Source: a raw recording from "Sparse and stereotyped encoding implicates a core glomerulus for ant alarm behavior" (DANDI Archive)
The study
The authors image odour-evoked calcium responses in the antennal lobe, the brain's first smell centre, of living clonal raider ants (Ooceraea biroi). They ask how alarm pheromones are represented across its glomeruli and how alike this is between individuals. The collection covers alarm pheromones, general odorants and a paraffin oil control.

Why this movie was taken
It is one of many, from the unilateral alarm pheromone set; it was not chosen for what it shows and may be uneventful. A 92-99-day-old adult worker (ObirOrco-QF2, 15xQUAS-GCaMP6s, ie1-DsRed) received the alarm pheromone 4-methyl-3-hexanol (12%) from 2.3 to 7.3 s. GCaMP6s in olfactory sensory neuron axons brightens as calcium rises. Right antennal lobe; up is lateral, right anterior, but the picture may be rotated or mirrored. Left: fluorescence, dim planes brightened. Right: largest rise over baseline (first two volumes) among the planes, black 0% or less to white +150%; falls are not shown. Maximum projection of 8 of 33 planes, 35-140 µm deep, 15 µm apart, so depth is lost. 40 volumes, about 1.2 s apart, 0-47.18 s; 0.385 µm per pixel. Sideways shifts were corrected per plane; bleaching was not. Movement or depth drift can cause speckle, patches or bright edges on the right.

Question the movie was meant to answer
Does fluorescence in the antennal lobe change around the odour pulse, and if so where, when and for how long?

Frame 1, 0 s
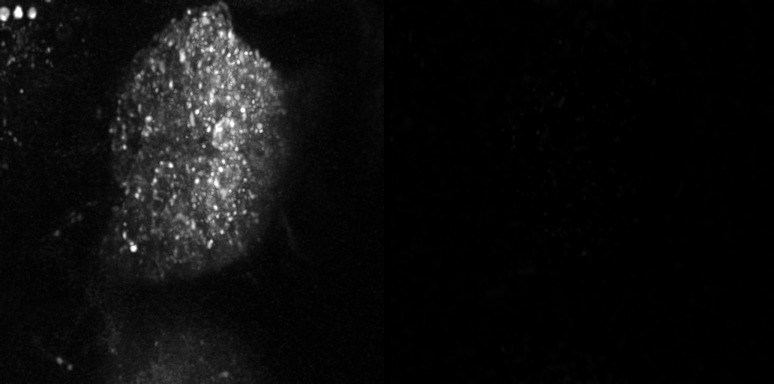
The right antennal lobe is filled by the axon terminals of olfactory sensory neurons arriving from the antenna. Orco, the co-receptor shared by odorant receptors, drives GCaMP6s in these neurons, so the signal is sensory input rather than the projection neurons or local interneurons it feeds. In insects generally, axons sharing a receptor converge on the same glomerulus, and clonal raider ants have about 500 glomeruli. When an odorant opens receptor-Orco channels on the antenna, spikes travel to the terminals, calcium enters through voltage-gated channels and drives transmitter release, and GCaMP6s brightens. The coming pulse of 4-methyl-3-hexanol asks which glomeruli this alarm pheromone recruits, and whether their input ends with the odour or outlasts it.

For now the lobe is at rest, more than 2 s before odour. Resting GCaMP6s fluorescence already outlines it as an oval densely packed with puncta, probably axonal varicosities or local concentrations of sensor, with a few ring-like profiles that may be glomerular borders. These bright spots reflect sensor amount as well as calcium, so they do not identify active glomeruli. The change map is almost empty, with only faint scattered specks; since this volume helps define the baseline, that is expected and cannot by itself exclude steady spontaneous firing.

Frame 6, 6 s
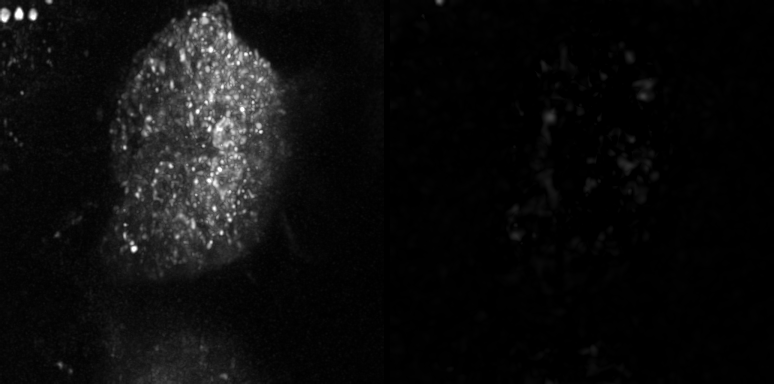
The lobe is now about 3.7 s into the pheromone pulse, and any sensory response is weak and not yet clear. Small patches of raised GCaMP6s signal appear inside the lobe, sparse at 4 s, firmer at 5 s and broader by 6 s. They form a loose band through the nominally posterior half and a cluster near the anterior margin, each well below the top of the scale. Some are compact enough to be glomeruli whose axon terminals are taking up calcium, and a lag of a second or two would fit odour delivery plus the slow rise of GCaMP6s.

The alternative is a slow depth drift. No glomerulus visibly brightens in the fluorescence, the brightest ring-like profile has dimmed slightly, and similar patches lie outside the lobe, one below it already present around odour onset. Whether the lobe patches fade after 7.3 s or keep creeping will help separate calcium from movement.

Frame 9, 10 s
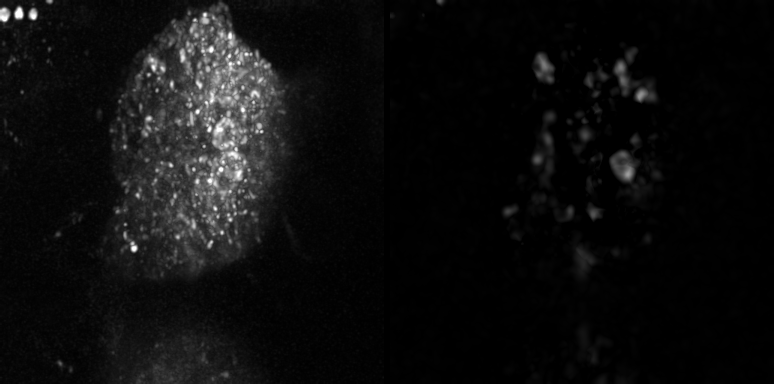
A small set of glomeruli is now responding clearly, with sensory terminal calcium still climbing after the pheromone command ended at 7.3 s. One rounded glomerulus toward the anterior side, about 11 µm across, gains roughly 15% at 7 s, 27% by 8 s and 40% by 10 s; a posterolateral one keeps pace. An elongated group just inside the anterolateral edge joins later, faint at 8 s and strong at 10 s, while a brighter spot nearer the margin, already up at 7 s, also strengthens. A diffuse patch at the lobe's medial pole rises with them. The two rounded glomeruli and the medial patch brighten in the fluorescence itself, whereas the already bright ring-like profile beside the anterior one does not. Such compact, selective gains favour calcium entry over the drift I considered earlier, at least here.

The stronger signal at the anterior glomerulus's rim could reflect terminals concentrated in its outer layer, as in honeybees (PMC4148592). Continued rise could come from odour reaching the antenna late, sustained firing or slow GCaMP6s kinetics; later decay should help narrow this down. The weaker posterior patches remain uncertain.

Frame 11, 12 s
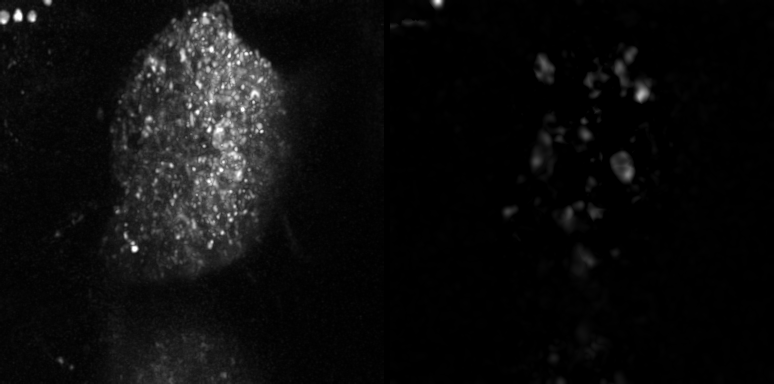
The calcium response has peaked and turned down in the two best-defined glomeruli: the anterior one holds near 40% at 11 s and loses about a third of that by 12 s, and the posterolateral one falls in parallel. The elongated group near the anterolateral edge, which peaked at 10 s, declines with them. Almost 5 s after odour offset all remain well above baseline, so clearance from their sensory terminals probably now outpaces calcium entry, with odour tailing off at the antenna. GCaMP6s decay must also shape the fall, so one volume cannot separate these causes.

The spot nearer the anterolateral margin goes the other way and continues to brighten, which could mean a slower response in another glomerulus. However, structures outside the lobe shift at 12 s and the whole lobe dims by about 3%, so a small movement may contribute to both the spot's gain and part of the others' decline. The medial patch stays up. The posterior band now includes a faint oval, possibly a weakly responding glomerulus.

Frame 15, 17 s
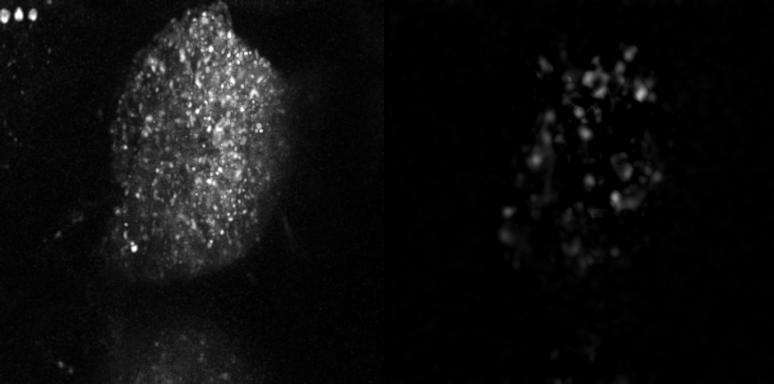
The two clearest pheromone-responsive glomeruli are returning toward baseline, though movement makes their decay hard to time. Calcium signal in the anterior one declines only slightly through 16 s, then drops at 17 s to a thinner, rim-weighted profile; the posterolateral one also shrinks most in that last volume. The medial patch fades more gradually from 13 s. Nearly 10 s after odour offset, some signal remains, consistent with calcium clearance and GCaMP6s decay outlasting weak residual firing or lingering odour.

Other structures rise as these fall. A spot medial to the anterior glomerulus grows from 13 s and spreads into an arc by 17 s, while a ring near the lateral margin emerges at 16 s. The posterior band, weak until now, steps up sharply at 17 s, its brightest patch nearly doubling within one volume. Delayed sensory input is possible, but this step coincides with the drop in the two responders and with changes in puncta across the lobe, so depth drift is probably a better explanation for much of it. The anterolateral margin spot now holds steady rather than continuing its earlier climb, and remains ambiguous.

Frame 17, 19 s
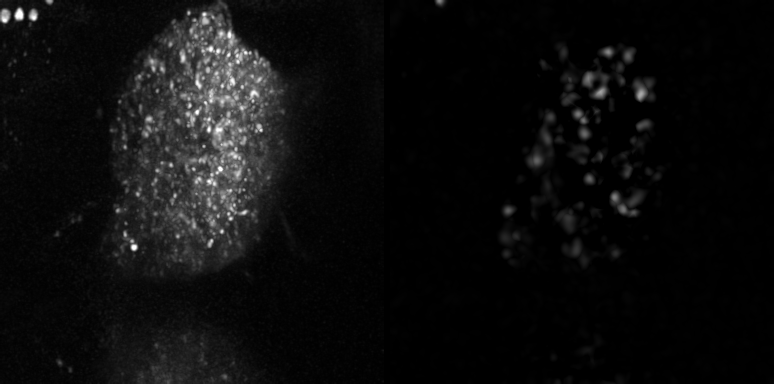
The response in the two clearest glomeruli is now mostly gone, about 12 s after the pheromone ended. The anterior one thins from a rim-weighted profile at 17 s to a faint fragment by 19 s, and the posterolateral one, already a weak remnant at 17 and 18 s, nearly vanishes by 19 s. Their parallel decline over successive volumes fits sensory terminals clearing calcium as input ends. GCaMP6s decay alone usually takes a few seconds, so the slow return probably also reflects lingering odour or weak firing.

The late-rising structures do not follow that course. The lateral ring persists, the arc medial to the anterior glomerulus breaks into separate spots, and a new patch appears between the anterior glomerulus and the anterolateral spot at 18 s, then stays. Such steps that plateau suggest tissue settled at a slightly different depth, rather than new odour-driven input. The anterolateral spot dims only slightly, so its early gain could be a longer-lasting response or the same displacement.

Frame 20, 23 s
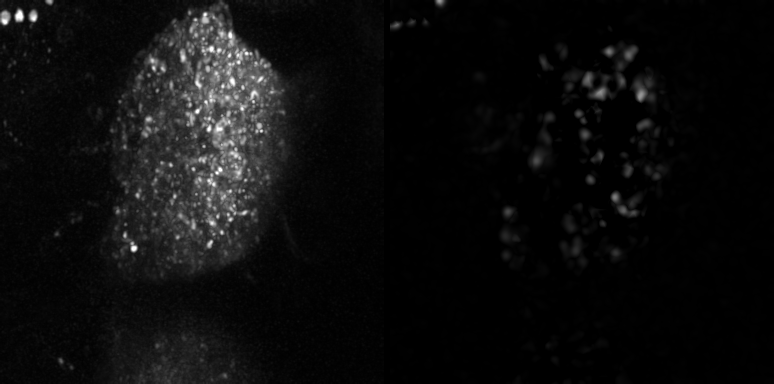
The pheromone-evoked input has largely ended, and the sensory terminals show no clear new recruitment. Where the anterior glomerulus responded, only fragments remain; a faint haze there at 21 s breaks up by 23 s, too brief and weak to count as renewed firing. The posterior band, which stepped up at 17 s, is now thinning: its medial tail disappears by 22 s and the rest dims, as does the faint oval near it. Because most of its gain came in that one step, tissue settling back or bleaching explains the loss better than calcium clearance.

The anterolateral spot, the patch medial to it, the lateral ring and the medial arc's brightest spots barely fade, about 16 s after odour offset. Calcium held this steady while the clearest responders recover would require continued firing in particular glomeruli; a lasting change in tissue depth seems more likely. Faint diffuse change outside the lobe's posterior edge at 22 and 23 s shows that some movement continues.

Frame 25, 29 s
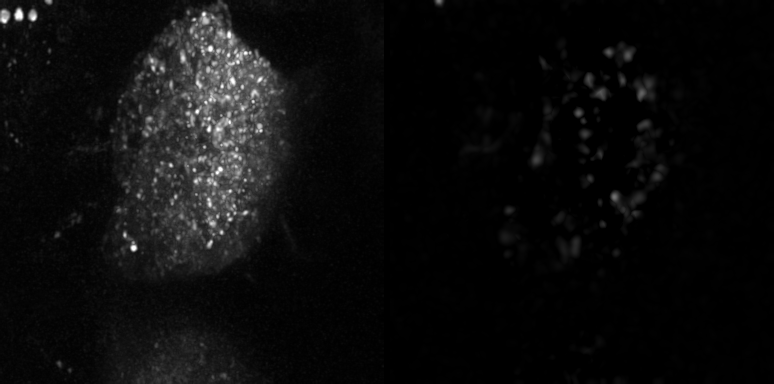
The sensory terminals show no renewed pheromone response, now nearly 22 s after odour offset. The anterior and posterolateral glomeruli that responded most clearly do not light up again, so this alarm signal probably reached the lobe as one episode of input rather than a repeating or self-sustaining one.

The remaining elevated signal is slowly shrinking: the lateral ring breaks into dimmer pieces, the medial arc thins, and the anterolateral spot weakens modestly by 29 s. So the plateau I described earlier was not permanent, but such gradual loss could reflect bleaching or further drift as well as calcium clearance. The posterior band's brightest patch persists, which makes slow recovery alone a less convincing explanation for it.

New patches gather along the anterior margin at 25 to 27 s and partly remain. A strand outside the posterior edge brightens from 24 s, then weakens, so tissue displacement probably explains both better than late recruitment of glomeruli.

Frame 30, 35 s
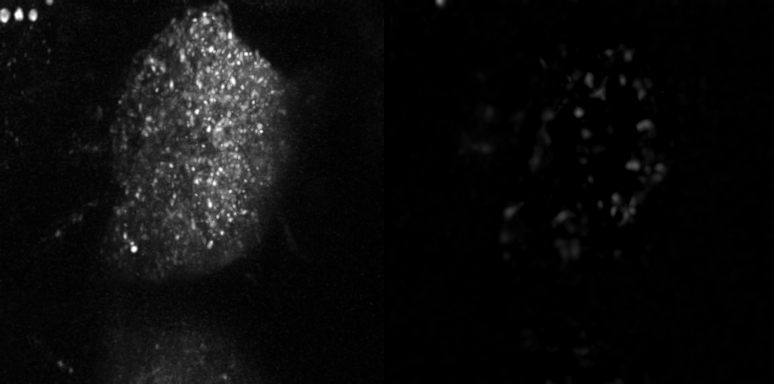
The sensory terminals show no new odour-driven input, now about 28 s after the pheromone ended. Taken whole, the two glomeruli that responded most clearly stay near baseline, adding to the evidence for a single episode of input.

What remains elevated mostly keeps fading. The posterior band's brightest patch, which still persisted at 29 s, dims unevenly to a weak streak by 35 s, and the patches near the anterolateral edge also weaken. Very slow calcium clearance is possible for the posterior patch, but bleaching or drift could produce the same decline this long after odour.

Along the anterior margin, the diffuse gain breaks up by 33 s, leaving compact spots. One of these, at the anterior border of the former anterior responder, more than doubles to nearly 40%, but it covers only a small part of that glomerulus and the rest does not follow, so a displaced varicosity is likelier than renewed odour input. A small patch in the medial half also firms up. Signal outside the lobe's posterior edge rises at 34 s and falls back by 35 s, so tissue is still moving in depth. These persistent spots therefore remain weak evidence for sustained firing.

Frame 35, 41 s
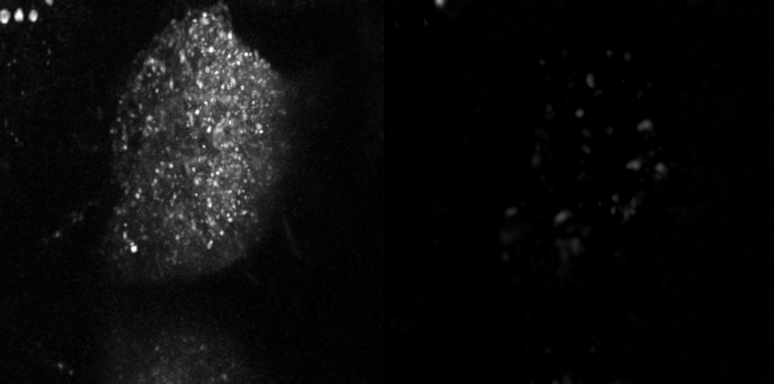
The sensory terminals show no sustained new pheromone response, now almost 34 s after odour offset. The anterior glomerulus as a whole remains near baseline. The posterolateral one flickers: its lateral part regains faint signal at 38 s, shows clearly at 40 s, and has gone again in the volumes after each. Its earlier response took several seconds to decay, and puncta elsewhere in the lobe change in the same alternating volumes, so a small back-and-forth movement explains this better than renewed firing.

The remaining gains mostly thin out slowly. The diffuse signal outside the lobe's posterior edge is nearly gone by 40 s, and much of the weak signal along the lateral side and posterior band fades with it. Loss both inside and outside the lobe points to bleaching or tissue shifting in depth rather than calcium clearance alone.

A few compact spots along the anterior margin and in the medial half stay in place, changing only modestly. One small central spot varies between volumes without a trend. Sustained firing in these spots cannot be excluded, but lasting displacement of bright varicosities remains more likely.

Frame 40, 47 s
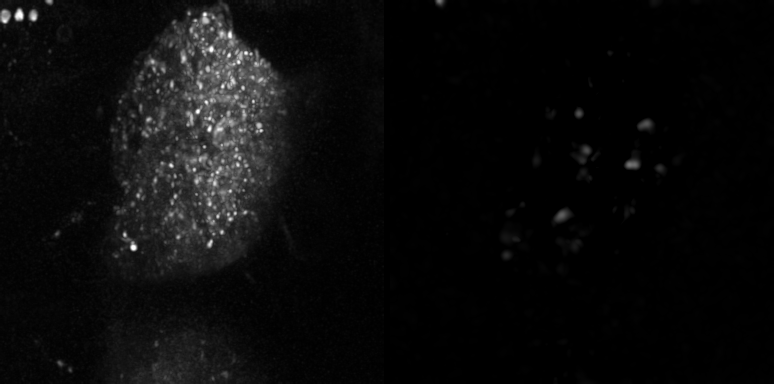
The sensory terminals end the recording without a second pheromone response, almost 40 s after odour offset. As whole glomeruli, the two clearest responders stay near baseline, apart from one more single-volume flicker in the posterolateral one at 42 s. The best-supported signal is therefore one transient input: apparent by about 7 s, strongest around 10 to 11 s and mostly gone by 19 s. That sparse, reversible pattern fits selective recruitment by 4-methyl-3-hexanol, although one trial without its control cannot show which glomeruli are specific to it.

Weak gains along the lateral side fade further from 44 s, while compact spots near the anterior margin and one in the medial half hold or sharpen. The spot at the anterior responder's border rises to about 50%, the strongest gain left in the lobe, yet the glomerulus around it stays dim. Medial to the variable central spot, a separate small radiating cluster builds over the last three volumes, and its fluorescence rises by about a quarter. Spontaneous firing could do this, but so could displacement of bright varicosities, and the recording ends before its course is known. Sustained firing in the persistent spots remains possible but unproven.

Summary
Olfactory sensory neurons carry odour signals from the antenna to glomeruli in the antennal lobe, where calcium entering their terminals triggers transmitter release onto second-order neurons. GCaMP6s therefore reports sensory input here, not the lobe's output. At rest, the terminals showed uneven fluorescence but almost no change. During the 4-methyl-3-hexanol pulse (2.3 to 7.3 s), weak gains appeared from 4 to 6 s, not yet separable from movement. From 7 to 8 s, two compact glomeruli, one anterior and one posterolateral, became distinct, each reaching roughly 40% above baseline. A group near the anterolateral edge and a patch at the medial pole rose with them. The clearest signals were strongest around 10 to 11 s, after odour offset, fell by about a third at 12 s and were mostly gone by 19 s, with no sustained second episode through 47 s. Such sparse recruitment fits odorant receptors selecting particular glomeruli, and the decline probably combines ending input, calcium clearance and sensor decay. From about 13 s, other spots and arcs rose out of step with these glomeruli, and the posterior band stepped up at 17 s; tissue displacement probably explains most of this.

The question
Largely answered. Fluorescence does change around the pulse: the anterior and posterolateral glomeruli are clear by 8 to 10 s, still well above baseline at 12 s and reduced to remnants at 19 s, so their response lasts roughly 10 to 12 s. Their compact shape, brightening in the fluorescence itself and reversal support real calcium input. A second 4-methyl-3-hexanol trial in the same ant supports this: signal rises from about 7 to 8 s at matching anterior, posterolateral, anterolateral-group and medial positions and is nearly gone by 17 s, though the anterior response is weaker. The anterolateral margin spot and posterior band do not recur there, so they are probably displacement. Exact onset is uncertain because the 4 to 6 s gains were weak. Spots remaining at 35 and 47 s, including one at the anterior glomerulus's border, do not establish sustained firing. Without a paraffin oil control, pheromone specificity is not shown.

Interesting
First, the anterior glomerulus's signal was stronger at its rim, at 10 s and again as it faded at 17 s. Sensory terminals may concentrate in an outer layer, as in honeybees (PMC4148592). Confidence is low to moderate, since projection and depth drift can also create rims; finely spaced optical sections with a presynaptic marker would test this.

Second, calcium kept rising after the pulse and took about 12 s to subside. Clear signal also began only some 5 s after the valve command, here and in the ant's second trial, so late arrival of odour at the antenna could explain much of the overshoot; lingering odour or continued firing could add to it. The delay is fairly secure, its cause is not; measuring odour with a photoionisation detector while recording antennal spikes, and varying pulse length, would separate these.

Third, the ring-like profile beside the anterior glomerulus was bright at rest, did not rise, and lost about 30% by the end, more than the lobe's 18%. In this same ant's 6-methyl-5-hepten-2-one recording, a glomerulus at the matching position starts dimmer, then rises to roughly double and stays high to the end. So it probably responds to another alarm pheromone but not this one, and may have begun this trial still active, perhaps from earlier odour. Confidence is moderate for the match and low for the carry-over; trial order, longer rests and a calcium-insensitive label would test it.

